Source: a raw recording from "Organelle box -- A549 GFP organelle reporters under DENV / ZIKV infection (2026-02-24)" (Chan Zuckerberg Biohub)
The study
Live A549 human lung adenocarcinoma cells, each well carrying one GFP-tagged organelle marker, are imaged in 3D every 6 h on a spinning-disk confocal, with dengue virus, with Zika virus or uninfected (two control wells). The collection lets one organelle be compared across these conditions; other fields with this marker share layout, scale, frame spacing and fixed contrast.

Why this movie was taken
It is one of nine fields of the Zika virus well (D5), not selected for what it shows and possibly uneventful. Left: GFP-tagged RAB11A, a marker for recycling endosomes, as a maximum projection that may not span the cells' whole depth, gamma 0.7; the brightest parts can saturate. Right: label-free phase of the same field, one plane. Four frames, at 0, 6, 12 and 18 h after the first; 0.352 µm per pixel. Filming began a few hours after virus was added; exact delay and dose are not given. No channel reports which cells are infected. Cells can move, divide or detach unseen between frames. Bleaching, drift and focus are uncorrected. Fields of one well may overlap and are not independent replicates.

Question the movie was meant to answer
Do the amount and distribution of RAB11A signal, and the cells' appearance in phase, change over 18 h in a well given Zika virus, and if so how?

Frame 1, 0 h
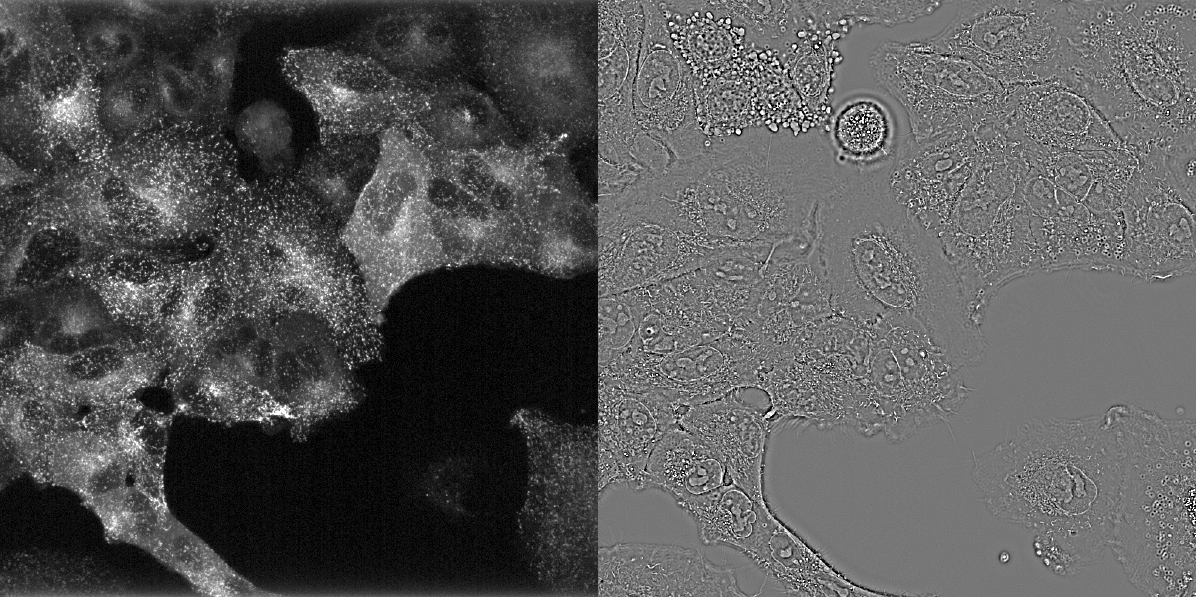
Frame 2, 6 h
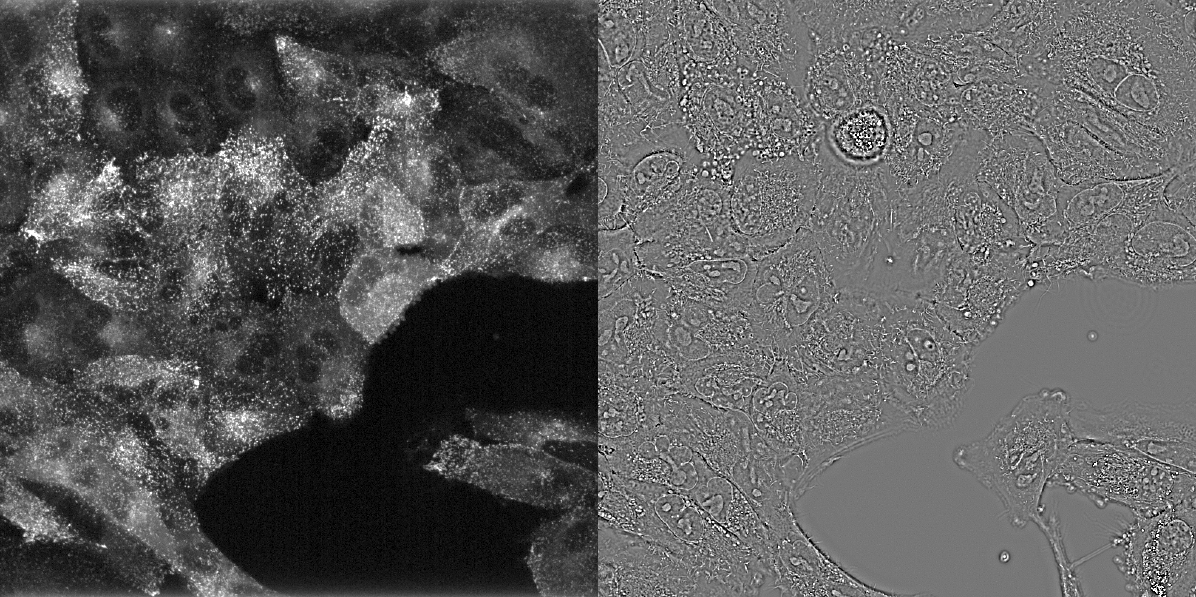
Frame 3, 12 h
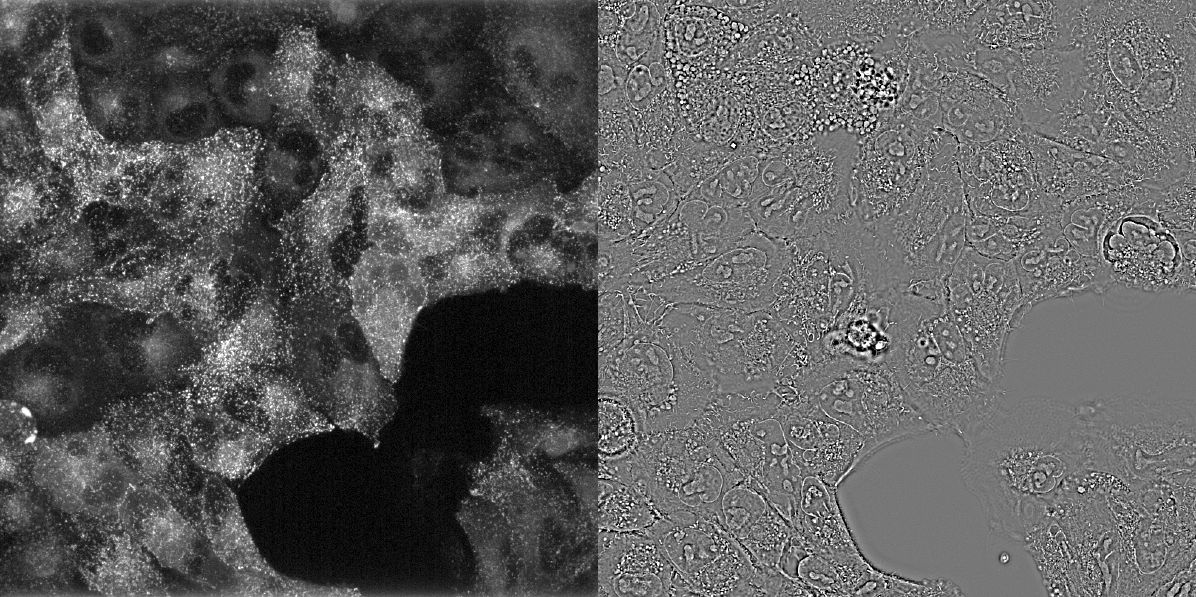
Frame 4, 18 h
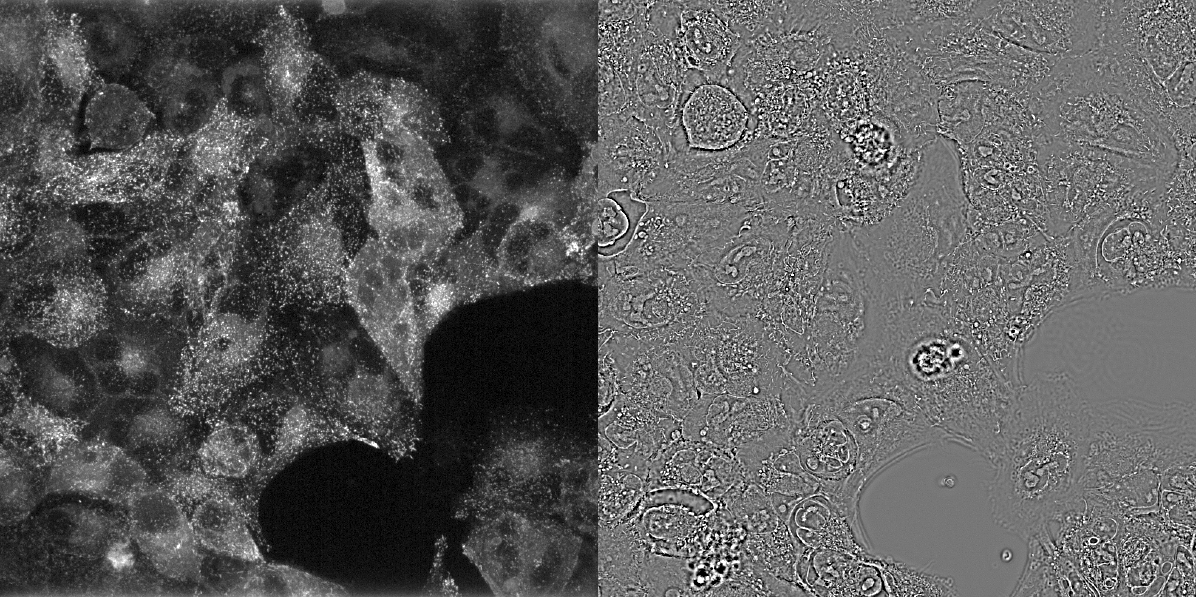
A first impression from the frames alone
Smooth clear spaces appear against nuclei, and in one cell they seem to shrink while the cell survives. Seen: sharply rimmed crescents or halos are absent at 0 and 6 h, present in two cells at 12 h and about five at 18 h. The first strongly affected cell keeps a lobed nucleus around a granular mass after most of its clear space is lost. The spaces are dark in RAB11A with no clear labelled rim, which argues weakly against swollen RAB11A endosomes. Known: Zika can cause ER-derived vacuolation [PMC6971992]. Inference: ER, macropinocytic or lysosomal vacuoles, retraction spaces, or a cell engulfed by another (entosis also pushes the host nucleus into a crescent). Partial reversal would suggest a dynamic compartment rather than a terminal step. Infection is unmarked.

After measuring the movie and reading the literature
Clear spaces beside nuclei in a Zika-treated well
In shuffled image crops, all 9 definite smooth clear spaces inside the cell sheet came from the last frame of three fields of the single Zika-treated well and none from two uninfected fields or one dengue field; some cap one side of the nucleus, but whether the virus causes them and what they are was not tested.

What cannot be answered here comes first: these movies do not show which cells are infected, no marker identifies the spaces, and there is only one Zika well. Cause and compartment are therefore untested.

What is seen is narrower. In phase, smooth sharply outlined spaces appear late within the cell sheet. In the main movie I saw none at 0 or 6 h, one clear case at 12 h, and two clear plus about three weaker ones at 18 h. The reader's second 12 h case is a rounded cell.

To compare wells I scored 144 shuffled edge crops from six fields. Nine were definite: 9 of 24 Zika crops at 18 h, 0 of 48 earlier Zika crops, and 0 of 72 dengue and uninfected crops. Two uninfected crops were 'possible', as were four Zika crops. I had already viewed most of the panels, 12 h was not scored, and some visible cases were missed. By well this is one of one against none of three, so a well effect remains open.

The nine are not one class. Four are plain crescents on one side of the nucleus; the other five include angular or irregular spaces that may be gaps beside retracting cells. In the clearest crescents the nucleus is lobed and the space opens toward granular cytoplasm, which favours a chamber in the same cell over a gap round a whole cell or entosis.

Several measurements do not help or go against this reading. Edge length at 12 h was larger in dengue than in the Zika fields, and overall phase contrast at 18 h was higher in Zika, favouring it at a fixed threshold. RAB11A was clearly lower inside some spaces but not in the 12 h cell or a ZIKV_6 cell, and spots follow some rims, so the claim of dark spaces without a rim is only partly right.

Data handling matters. The phase image is one plane, so it can hide spaces above or below in any well and can make one seem to shrink; the reported shrinkage is one cell in two frames. The GFP projection sums depth, so overlying cytoplasm can fill a space and stray spots can look like a rim. Projection cannot create the phase crescents; the reconstruction could sharpen their edges.

The record says nothing of this. The nearest paper opened, PMC6971992, already reports ER-derived vacuoles and paraptosis-like death with Zika. Only the single nuclear-capping shape in A549 may be new, and the primary paper could not be opened. Best reading: probably a new example of known Zika vacuolation, mixed with gaps beside retracting cells. Viral antigen and ER markers in several wells would decide.

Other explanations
1. Spaces between cells beside retracting or rounding cells, about 27%: fits angular crops 53, 76, 108 and perhaps 48 and 139 (5 of 9). The low GFP in the main movie's spaces (52-88) is still above its cell-free gap (14-19), but the excluded retracted cell reads the same (52-64), so GFP does not separate gap from vacuole. Fits poorly where the crescent opens onto the same cell's cytoplasm. Could be a virus effect too.
2. Endolysosomal or macropinocytic vacuoles, about 20%: smooth content, and RAB11A spots at some rims allow it; no marker tests it.
3. Entosis, about 8%: abstracts describe a crescent host nucleus and a vacuole round an inner cell. Most cases show no second, crescent nucleus; crowded ZIKV_6 cases could fit.
4. Optical, focus or reconstruction effect, about 5%: phase fine-detail energy rises 0->18 h in every field (Zika x1.64, 1.58, 1.40; dengue x1.47; uninfected x1.37, 1.16), so appearance changes without virus. It could well explain the apparent shrinkage, less easily the crescent shapes.
Across these compartments, a cause peculiar to well D5 (density, medium, position) rather than virus is about 25%.

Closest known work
Nearest opened: PMC6971992 (vacuole passages), a review: time-lapse and electron microscopy showed extensive ER-derived vacuoles in Zika-infected cells and paraptosis-like death. Same: Zika and vacuoles. Left as possibly new: single chambers capping the nucleus in A549 by label-free phase. The primary source, Monel et al. 2017 (PMC5470047), was not available, so I cannot say it lacks this form.
PMC7508361 (passages): Zika myoblasts, vacuolation and nuclear alterations by EM at 48 h; other cell type, fixed.
PMC7697661 (passages): Zika hNPCs, numerous vacuoles by EM; states Monel's vacuoles were ER-derived in fibroblasts, astrocytes, HeLa.
PMC9555206 (passages): virions around membrane-delimited vacuoles at 9-16 h, more vacuoles at 72 h in hNPCs.
PMC9431523 (passages): Zika in A549, impedance and light microscopy of cytopathic effect; no vacuoles in passages read.
PMC13517270 (abstract only): ER-derived Zika replication compartment beside the nucleus; link to the granular mass untested.
PMC10907354, PMC7563411 (abstracts only): entosis with crescent host nucleus; the rival.

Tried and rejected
Automatic edge length as a vacuole measure: rejected; it mixes cell borders and debris, dengue exceeds Zika at 12 h, and higher overall contrast favours Zika at 18 h. GFP level as a test of vacuole versus gap: inconclusive; results differ between cells, and two reference points were poor (main (350,250) is not gap; the ZIKV_1 'gap' reading of 72 was not verified as cell-free). The left-border 12 h and (115,115) 18 h cells as the same structure: rejected. Shrinkage as a measured volume: not attempted. An uninfected double nucleus with a dark arc (crop 104) was scored only possible and kept in the count.

